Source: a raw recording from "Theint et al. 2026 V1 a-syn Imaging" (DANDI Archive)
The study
The authors inject alpha-synuclein pre-formed fibrils, which seed aggregates, or a control solution into primary visual cortex (V1) of Thy1-jRGECO1a mice, then image the awake mice through a cranial window over the following months, as a model relevant to Lewy body dementia.

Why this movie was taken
It is one of many recordings made to measure spontaneous and visually evoked activity. Mouse 329, awake and head-fixed before a black screen, 5 months after injection; the file does not say which injection. Two-photon imaging 63 µm deep in V1. Left: jRGECO1a fluorescence, which brightens in neurons and their processes when they fire; it does not report aggregates. Right: same field, dF/F against each pixel's 30th percentile in this clip, 0% black to +98% white; faint flickering grain is photon noise. 600 of 3000 raw frames (10 Hz), 4 averaged per frame, so 0.4 s per frame, 0 to 59.6 s; brief events are blurred. Pixels 1.1 µm, each panel about 410 µm wide. Frames were rigidly aligned, cropped and smoothed; motion in depth remains and bleaching is uncorrected. Orientation may be rotated or mirrored. No stimulus times are given.

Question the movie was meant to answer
What spontaneous activity do V1 neurons show without a visual stimulus, and does alpha-synuclein pathology affect it?

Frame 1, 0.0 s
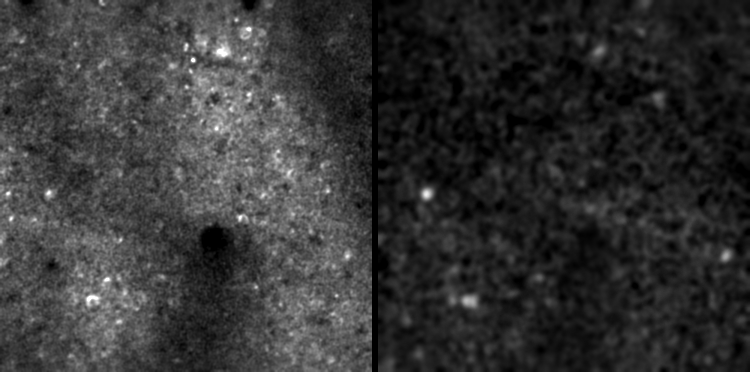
This is the superficial cortex of an awake mouse, 63 µm down in V1, probably at the top of layer 2. Dozens of small rings are excitatory somata whose nuclei exclude jRGECO1a, which the Thy1 promoter drives mainly in pyramidal neurons. Layer 1 holds few such cells and usually ends deeper, near 120 µm in other V1 imaging (PMC7092962), so the cortex may be thinned or compressed under the window. The mottled glow between the rings is densely packed dendrites and axons. Spikes or strong dendritic depolarisation open calcium channels, calcium binds the sensor and fluorescence rises; in V1 of Thy1-jRGECO1a lines it halves within 110-180 ms once firing stops (PMC6181368). The unlabelled round gap with a dim zone beside it is probably a blood vessel, which carries no indicator and absorbs light.

With only a black screen, activity must come from recurrent, thalamic and arousal-related inputs. Seeded alpha-synuclein could disturb synapses and excitability, but this mouse's injection is not given, so this clip alone cannot test that.

At the start few somata fire: a compact site near one edge is strongest, with another over a ring-shaped soma at lower left. The neuropil is not silent, since it sits about 10% above its own resting level across the field. That suggests weak, distributed input alongside sparse somatic firing.

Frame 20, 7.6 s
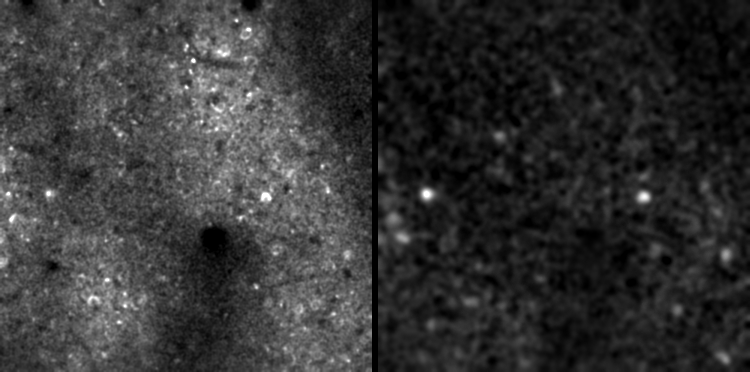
Spontaneous firing passes among small, changing sets of neurons. The ring-shaped soma at the vessel's upper margin fires hard from 0.4 to 1.2 s. A soma at mid-left follows at 1.6 to 2.0 s, and the lower-left ring-shaped cell peaks at 2.4 s. A thin process near the upper edge brightens along its length at 1.6 and 2.4 s, probably a calcium-filled dendrite. The process and the lower-left cell are back near baseline by 4.0 s. The sensor decays within a fraction of a second, so signals that last about a second imply repeated spikes. A cell at the lower edge fires alone at 4.4 s. At 7.6 s the compact site active at the start is strong again, together with another ring-shaped cell above and beyond the vessel, so the same cell or process probably fires repeatedly.

The neuropil stays about 10% above rest through 2.4 s and falls to near zero by 3.2 s. It is only partly raised between 4 and 6 s, nearly vanishes at 6.4 s and returns to 10% at 7.6 s. The tissue's fine texture and its steady bright puncta change little across these swings, so shared synaptic or arousal-related input is a better explanation than motion in depth, though nothing here records arousal.

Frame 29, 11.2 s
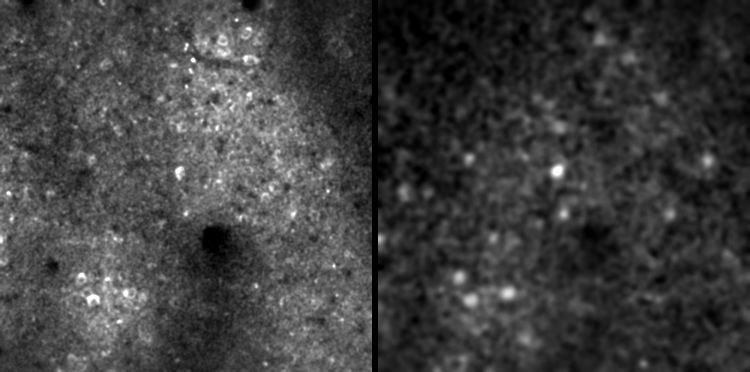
The network moves from a few active cells to a brief moment when many fire together. The two sites active at 7.6 s stay bright at 8.0 s, when neuropil across the field also peaks, and are near baseline by 8.8 s, which fits calcium clearance and sensor decay after a burst. A soma at the vessel's upper margin is active from 9.6 to 10.0 s in almost silent neuropil. By 10.4 s it has faded, while a close neighbour and a site below it brighten.

Within the next 0.8 s a different set rises: three neighbouring somata at lower left, including the ring-shaped cell active at 2.4 s, a stronger cell above the vessel, and several scattered sites. The neuropil rises with them over the whole field, from near rest at 10.4 s to about 16% above rest at 11.2 s, so shared recurrent or arousal-related input probably reaches dendrites and axons as well as somata. The tissue's fine texture is unchanged, and bright puncta that do not respond to calcium do not brighten, so a depth shift or a general brightening of the image is unlikely to have made this rise. It is real co-activation, but modest, and only a minority of somata fire strongly.

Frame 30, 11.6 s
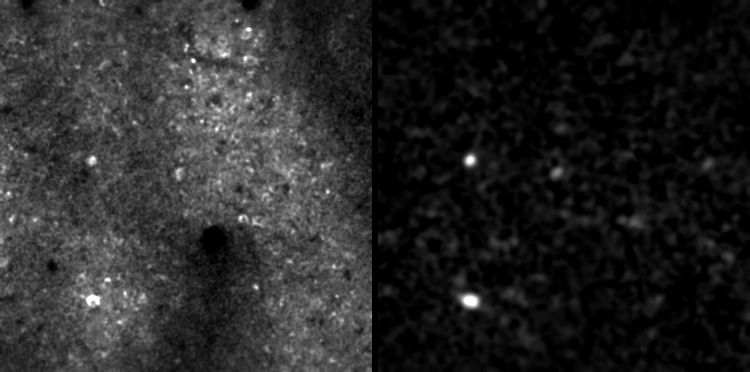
Two cells keep firing while the rest of the group drops out. The lowest of the three lower-left somata and a compact cell farther up on the same side, both already active at 11.2 s, brighten further. Calcium entry during further spikes is therefore outpacing its clearance. They rise against a falling neuropil and could share input, but one coincidence cannot show that.

The other two lower-left somata fall to about a quarter of their signal within 0.4 s, and the strong cell above the vessel to less than half. Neuropil drops from about 16% to 3% above rest. This is fast, but no faster than the sensor allows, since in Thy1-jRGECO1a V1 its signal halves in 110-180 ms (PMC6181368). So most of the group probably stopped firing soon after 11.2 s, and the event was a short volley. Two rings beside the vessel look clearer now, so a small plane change may add to the loss, but it is not needed to explain it.

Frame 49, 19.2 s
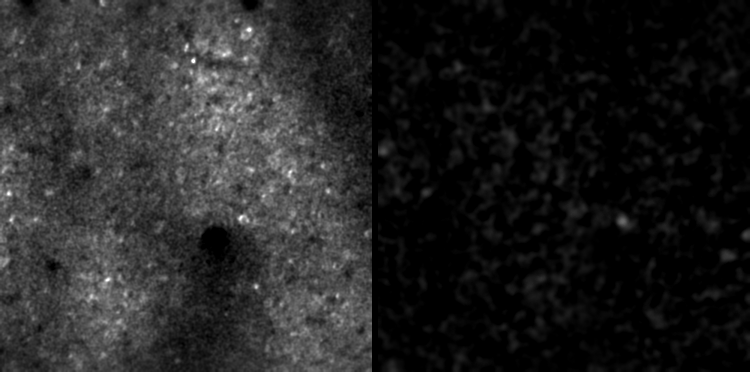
The network falls back from the two strong bursts to weak, sparse firing, with one more strong burst on the way. Both earlier cells are near baseline by 12.8 s. A different soma at upper left fires strongly at 12.4 s and is silent by 13.6 s. A scattered group above the vessel follows, led by one ring-shaped soma at 12.8 to 13.2 s. By 15.2 s other ring-shaped cells there lead instead, and a thin curved process, probably a neurite, brightens faintly at lower left. A cell at the lower edge fires alone at 16.4 s and a weak site at upper left follows at 16.8 s. Activity is almost absent at 18.0 s and remains weak at 19.2 s, when the soma at the vessel's margin begins to rise against quiet neuropil, so it is probably starting to fire.

Neuropil rises with the group firing at 12.8 s, vanishes by 13.6 s, and rises more weakly with the second group at 15.2 s. Firing somata and neuropil rise and fall together while the tissue's fine texture stays the same, which fits input shared by cells and processes better than motion in depth.

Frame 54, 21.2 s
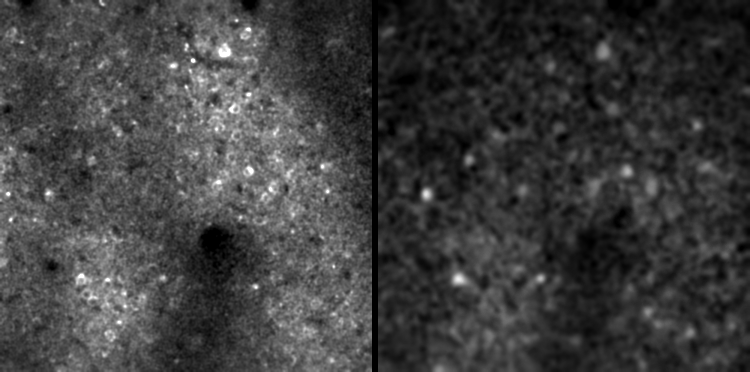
Spontaneous firing picks up again as a rapid relay through different neurons, while the neuropil builds steadily under it. The soma at the vessel's margin brightens from 19.2 to 20.0 s while the neuropil stays silent, so it fires without any field-wide drive. A cell near the top and one at the lower edge join at 20.0 s. By 20.4 s the top cell peaks with a ring-shaped soma midway to the vessel, and a cell at far left leads at 20.8 s. The far-left cell is already fading at 21.2 s as a lower-left soma strengthens.

The staggered peaks fit short bursts under weakly shared drive, though at 0.4 s per frame they cannot establish that one cell excites the next. Neuropil climbs from zero at 20.0 s through 4 and 8% to 15% at 21.2 s. The tissue's fine texture holds through this gradual build-up, so growing recurrent or arousal-related input is a better explanation than a change of plane.

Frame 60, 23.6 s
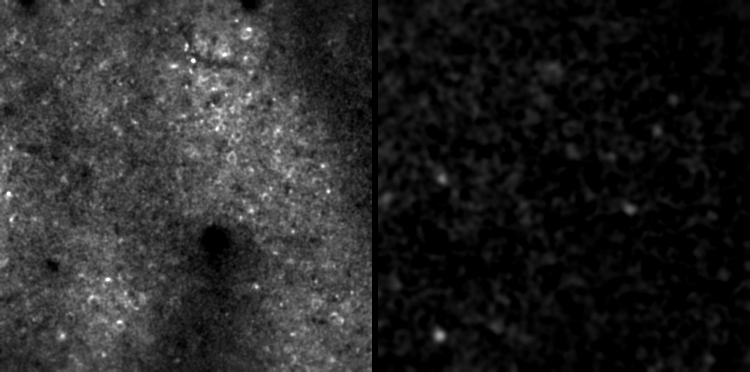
The network passes through another staggered run of firing under raised neuropil, then falls almost silent. As the far-left and lower-left somata fade, a site at the left edge peaks at 21.6 s and two sites at upper left follow at 22.0 s. The soma above the vessel, active at 21.2 s and much weaker in between, brightens strongly at 22.4 s together with a cell at the lower edge, so it fired a second burst. A thin process left of the vessel lights along its length and remains faintly visible at 22.8 s, probably a dendrite or axon carrying a calcium signal.

Neuropil is highest at 22.4 s, about 18% above rest, then declines over more than a second, through 14 and 7%, to 2% at 23.6 s. A decline this slow outlasts the sensor's own decay, so input to the neurites probably waned gradually. Fine texture is stable throughout, so depth motion is not needed. By 23.6 s one lower-left cell is bright against the dark neuropil, with weaker sites at far left and at the vessel's upper margin, probably isolated firing.

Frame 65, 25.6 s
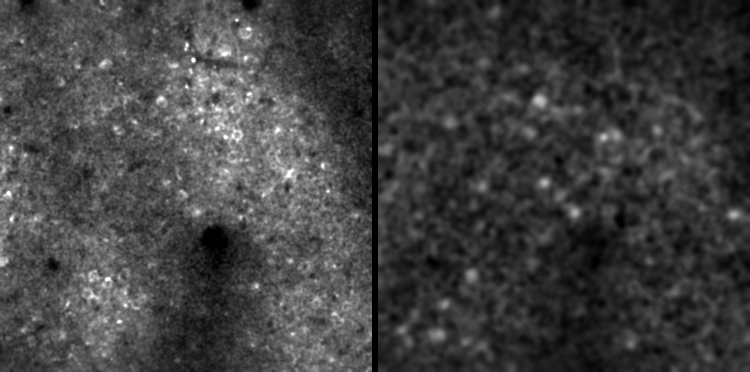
The network stays almost silent for nearly another second, then many sites brighten together. The lower-left cell bright at 23.6 s is at baseline by 24.0 s, while a different, weaker site closer to the vessel appears and strengthens at 24.4 s against dark neuropil, probably a little real firing. At 24.8 s other sites lead, including an elongated lower-left profile and a soma at mid-left, as neuropil rises briefly. Most fade by 25.2 s.

At 25.6 s the neuropil jumps to about 17% above rest in all parts of the field, with a soma at upper left, a close pair of ring-shaped cells above the vessel and several scattered sites. Two thin processes near the top brighten faintly, perhaps dendrites carrying calcium signals. Shared arousal-related or recurrent input could recruit them together. Fine texture is as similar to the previous moment as at any quiet time, and steady puncta do not brighten with the neuropil, so motion or a general brightening is a poor explanation. The soma at the vessel's margin shows as a small dark spot because its fluorescence hardly rises while its surroundings do: it does not join in. The event is close to synchronous at this time resolution, but its source is not recorded.

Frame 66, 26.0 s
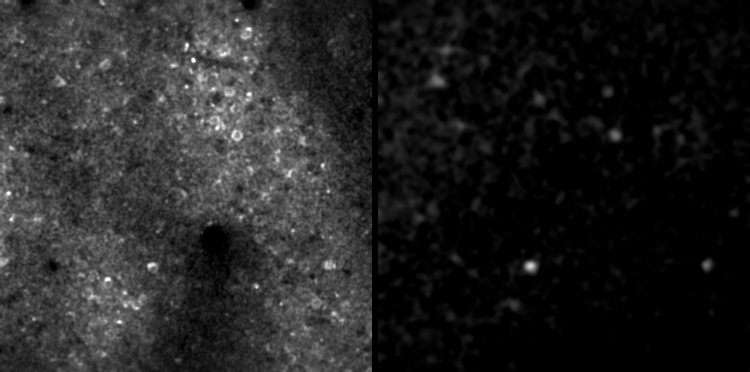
The broad brightening lasts no more than one frame, and the network returns to a few isolated active cells. Neuropil drops to baseline or below over most of the field within 0.4 s, keeping a faint signal mainly at upper left, and the two thin processes near the top disappear. Because jRGECO1a can halve its signal in 110-180 ms in such mice (PMC6181368), little should remain 0.4 s after a short shared volley. Fine texture is unchanged from 25.6 s, so an abrupt end to the input is a sufficient explanation.

Against the dark neuropil, a ring-shaped soma between the lower-left group and the vessel is now brightest, having doubled since 25.6 s while its surroundings fell, so it is firing. Another cell on the opposite side of the vessel is weaker but also rising, and one at upper left stays moderately active. Of the close pair above the vessel, one cell keeps most of its signal while its neighbour is near baseline, so the first probably went on spiking after the volley ended.

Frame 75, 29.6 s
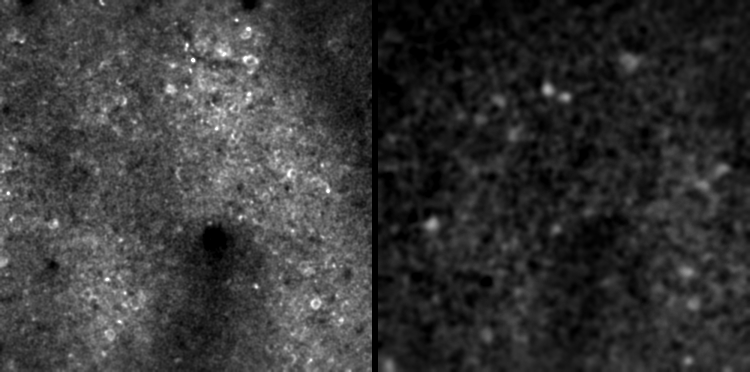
Firing becomes sparse again, flares in one cell beside the vessel, then gives way to a field-wide rise. The ring-shaped soma between the lower-left group and the vessel is still the brightest site at 26.4 s, at about half its 26.0 s signal while almost everything else is dark. It fades further by 26.8 s, as its firing stops and calcium is cleared.

The soma at the vessel's margin is weak at 27.2 s and peaks abruptly at 27.6 s, when it is almost the only active cell in the field and the neuropil is silent. It is still strong at 28.0 s, when a few weaker sites join on that side, and fades through 28.4 s as other cells take the lead. Its burst therefore precedes its neighbours' activity and needs no field-wide drive.

After near silence at 28.8 s, neuropil rises in two steps, to 5% at 29.2 s and 11% at 29.6 s. A close pair and a soma near the top and another at mid-left stand out. Arousal-related or recurrent input could drive this. Fine texture stays constant, so depth motion is a weak rival.

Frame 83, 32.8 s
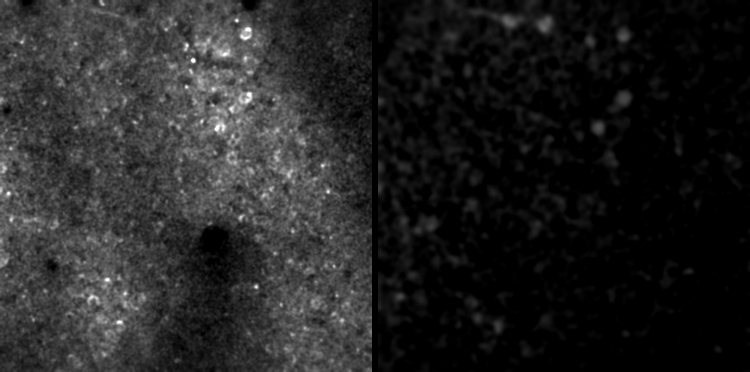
Spontaneous firing builds from near silence into a staggered run across many neurons, then dies away. More than half of the broad rise at 29.6 s is gone by 30.0 s while the rings look unchanged, so brief shared input is the likely source.

The soma at the vessel's upper margin fires strongly at 30.8 s and has largely faded by 31.2 s, when two adjoining lower-left somata and a short process at far right brighten. One of that pair has halved by 31.6 s while its neighbour stays bright. A soma below and beyond the vessel is moderately active at 31.2 s, stays near its peak from 31.6 to 32.0 s, and is near baseline by 32.8 s. Holding its peak that long means it kept spiking before calcium was cleared.

The run peaks at 32.0 s in two touching somata near the top. One is already active at 31.6 s, and its neighbour rises steeply to become the brightest cell in the field and outlasts it to 32.4 s. Adjacent cells firing within 0.4 s of each other may share input, though some optical spill between them is possible. A thin process along the upper edge, clearest at 32.4 s, fades with the rest at 32.8 s as neuropil returns to baseline, which fits the end of firing followed by sensor decay.

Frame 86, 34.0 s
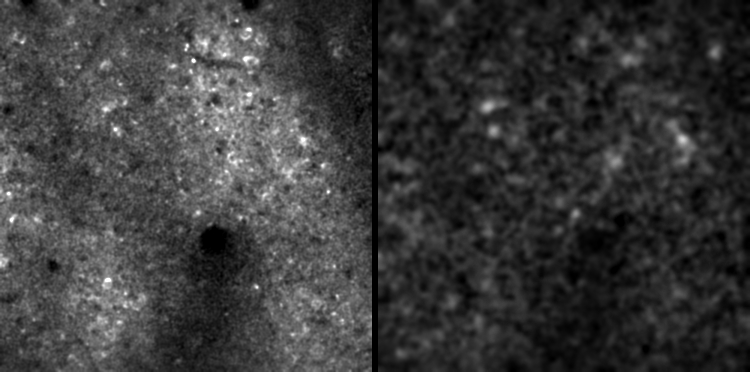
A single neuron fires out of near silence, then weaker activity spreads across the field. A ring-shaped soma midway between the top of the field and the vessel is almost at baseline at 32.8 s. It becomes by far the brightest site at 33.2 s while the neuropil stays dark. At 33.6 s it keeps about two-thirds of that signal, when weaker sites appear on either side, and by 34.0 s only a broad remnant is left at or beside it. The sensor would lose most of its signal in 0.4 s if firing stopped at once, so the cell probably spiked for several hundred milliseconds. Such an isolated event needs no field-wide drive.

At 34.0 s the neuropil brightens in every part of the field, with a close pair at upper left and an elongated cluster toward the far right leading. Arousal-related or recurrent input could reach dendrites and axons together. Fine texture changes no more than between quiet moments, so the rise is probably real, though what recruited it is not recorded.

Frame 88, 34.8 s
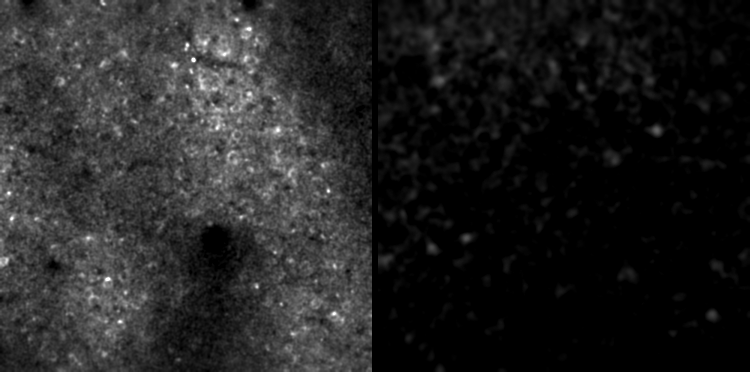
The field-wide rise dies away over 0.8 s, while two widely separated sites become active against the decline. The close pair at upper left and the elongated far-right cluster are nearly gone by 34.4 s. A compact site just inside that cluster and a probable soma at lower right then stand out, and both remain, dimmer, at 34.8 s. Their appearance while neuropil falls, and their gradual dimming in place, fit short spike bursts followed by calcium clearance.

Neuropil falls in two steps, from 14% to 5% and then to zero, lasting longest toward the top. Fading shared input with rapid sensor decay accounts for this, because fine texture stays the same through both steps. The tissue shifts slightly sideways around 34.4 s, by well under a micrometre, too little to remove the signal. The ring-shaped soma above the vessel keeps losing signal through 34.8 s, with no sign of a second burst.

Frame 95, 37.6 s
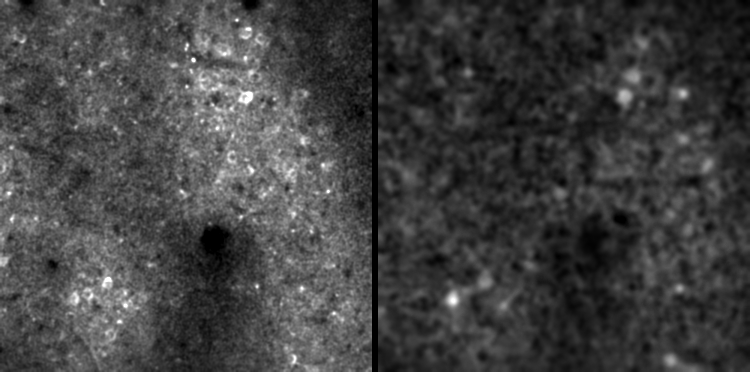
After near-total silence, the network shows isolated firing and then a broader rise. At 35.2 s almost every neuron and neurite is at or below baseline. By 36.0 s a single soma above and to one side of the vessel fires while the neuropil stays dark; it no longer stands out at 36.8 s. As at 33.2 s, this needs no field-wide drive.

At 36.8 s a ring-shaped soma near the top leads, with a thin process along the upper edge, probably a dendrite or axon, as neuropil rises briefly to 7%. By 37.2 s soma and process have each lost about three-fifths of their signal, as expected of calcium clearance and sensor decay.

Neuropil dips to 3% at 37.2 s and jumps to 17% at 37.6 s over the whole field, when somata above the vessel, at lower left and at the lower edge brighten. Recurrent or arousal-related input could recruit them. Fine texture is unchanged, and the selective brightening of a few somata supports real firing. The soma at the vessel's margin appears as a dark spot only because it stays near baseline while the neuropil around it rises.

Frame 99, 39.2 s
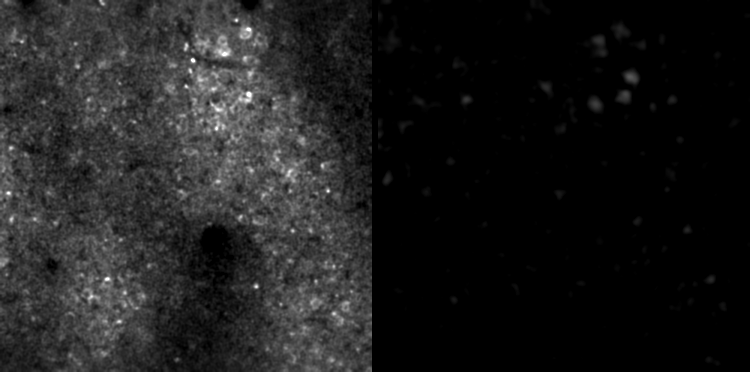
The network produces one of its richer runs of firing, centred on a cluster of somata above the vessel, then drops almost to silence. One soma in that cluster stays active from 37.6 to 38.8 s, longer than a single short burst should last, so it probably kept spiking. Its close neighbour is bright at 37.6 s, near neuropil level at 38.0 and 38.4 s, and bright again at 38.8 s, probably a second burst. A third joins at 38.4 s. A lower-left soma far from this cluster is bright at 37.6 and 38.0 s, weak at 38.4 s and bright again at 38.8 s, so it too fired twice, partly in step with the neighbour. Just above and left of the vessel, a compact cell is moderately active at 38.0 s, peaks at 38.4 s and fades in place.

Neuropil declines slowly, from 17 to 9%, while these cells fire and re-fire. Separate cells following different time courses cannot come from one change of plane; shared input with cell-specific firing would fit.

At 39.2 s the three clustered somata keep dim remnants, consistent with sensor decay, and neuropil is at baseline. Fine texture also changes somewhat here, so a small shift in depth may add to the abrupt loss.

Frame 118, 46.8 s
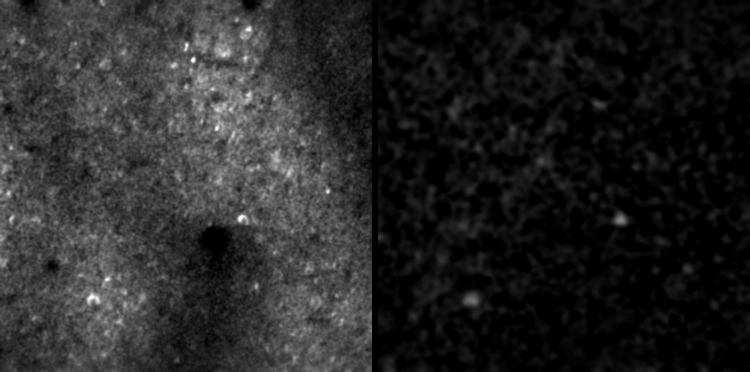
The network goes from one neuron's long, strong burst to repeated bursts in a few other cells. The soma at the vessel's upper margin rises at 39.6 s and is by far the brightest site from 40.0 to 40.8 s while the neuropil stays dark. That plateau far outlasts the sensor's decay, so it kept spiking. Most of the signal is gone by 41.6 s, and weak signal persisting at 43.2 s suggests a few further spikes.

From 41.6 to 42.8 s an elongated lower-left profile and a site at the upper edge fire as strongly, each for more than a second, while neuropil remains low. The elongated profile is silent at 43.6 s and fires a second burst at 44.8 to 45.2 s. A neighbouring lower-left soma, weakly active at 43.2 s, joins that second burst and is then the brightest cell in the field. They may share input, since both go from near silence to strong firing within 0.8 s.

At 46.8 s that soma is weakly active and the vessel-margin soma is rising again. Many rings blur abruptly between 46.4 and 46.8 s, so depth or fast motion is likely at that moment and the weaker signals there are less secure.

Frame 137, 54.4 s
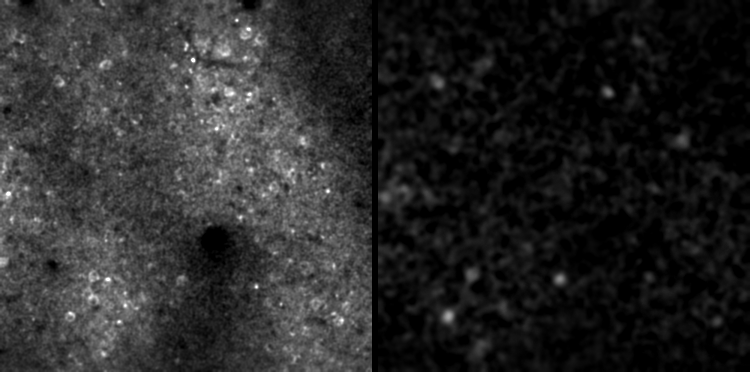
One neuron's strong burst gives way to firing in changing groups of cells. The soma at the vessel's margin, weak at 46.8 s, is by far the brightest site from 47.2 to 48.0 s while the neuropil is dark. It falls by half at 48.4 s and is weak by 49.2 s. It was therefore already firing at 46.8 s, and it fires again, less strongly, at 50.8 s.

By 49.2 s a lower-left soma leads, with a close pair at far right, and a soma beside the vessel peaks at 49.6 s. One of the far-right pair is active at 50.0 to 50.8 s, near baseline at 52.0 s and active again at 53.2 s beside a much stronger neighbour, probably a second burst. Between these, a cell at lower right fires almost alone from 52.4 to 52.8 s against quiet neuropil. The strong far-right neighbour holds its peak through 53.6 s and keeps a dim signal at 54.4 s.

Neuropil rises broadly at 50.4 s, sparing the indicator-free vessel, then falls by 51.2 s, partly recovers and is low again at 52.0 s as a mid-left cell leads. Here the fine texture changes and the tissue shifts slightly sideways, so the mouse may have moved; motion, arousal-related input or both could underlie this rise.

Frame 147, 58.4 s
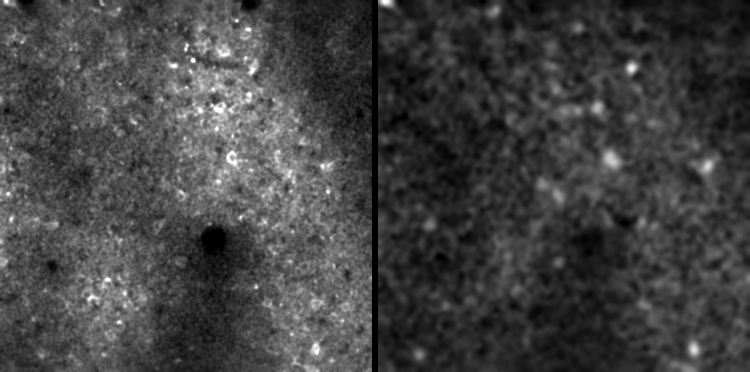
The network passes through one more sparse run of firing, then enters one of its broadest rises. After near silence at 55.2 s, a soma above and to the right of the vessel and another beside the vessel fire at 55.6 s. At 56.0 s four somata around the vessel are strongly active together, the one beside it most. By 56.4 s the first leaves only a faint remnant. The one beside the vessel keeps over half its signal, so it probably went on spiking. Another soma near the first fires almost alone at 56.8 s. One weak site on the right lingers in place through 57.6 s as the rest fall almost silent.

Two lower-left cells lead at 58.0 s as neuropil rises, and by 58.4 s it is about 18% above rest across most of the field except around the vessel. A ring-shaped soma above the vessel and sites near the top, far right and lower right now lead. The soma at the vessel's margin stays near baseline and so looks dark. Fine texture changes more here than at almost any other time, so depth motion probably contributes. Body movement could link motion and firing, but in other mice locomotion in darkness changes baseline activity in few V1 excitatory neurons (PMC5030095, PMC5946730). Without behavioural records, this clip cannot separate movement from network drive.

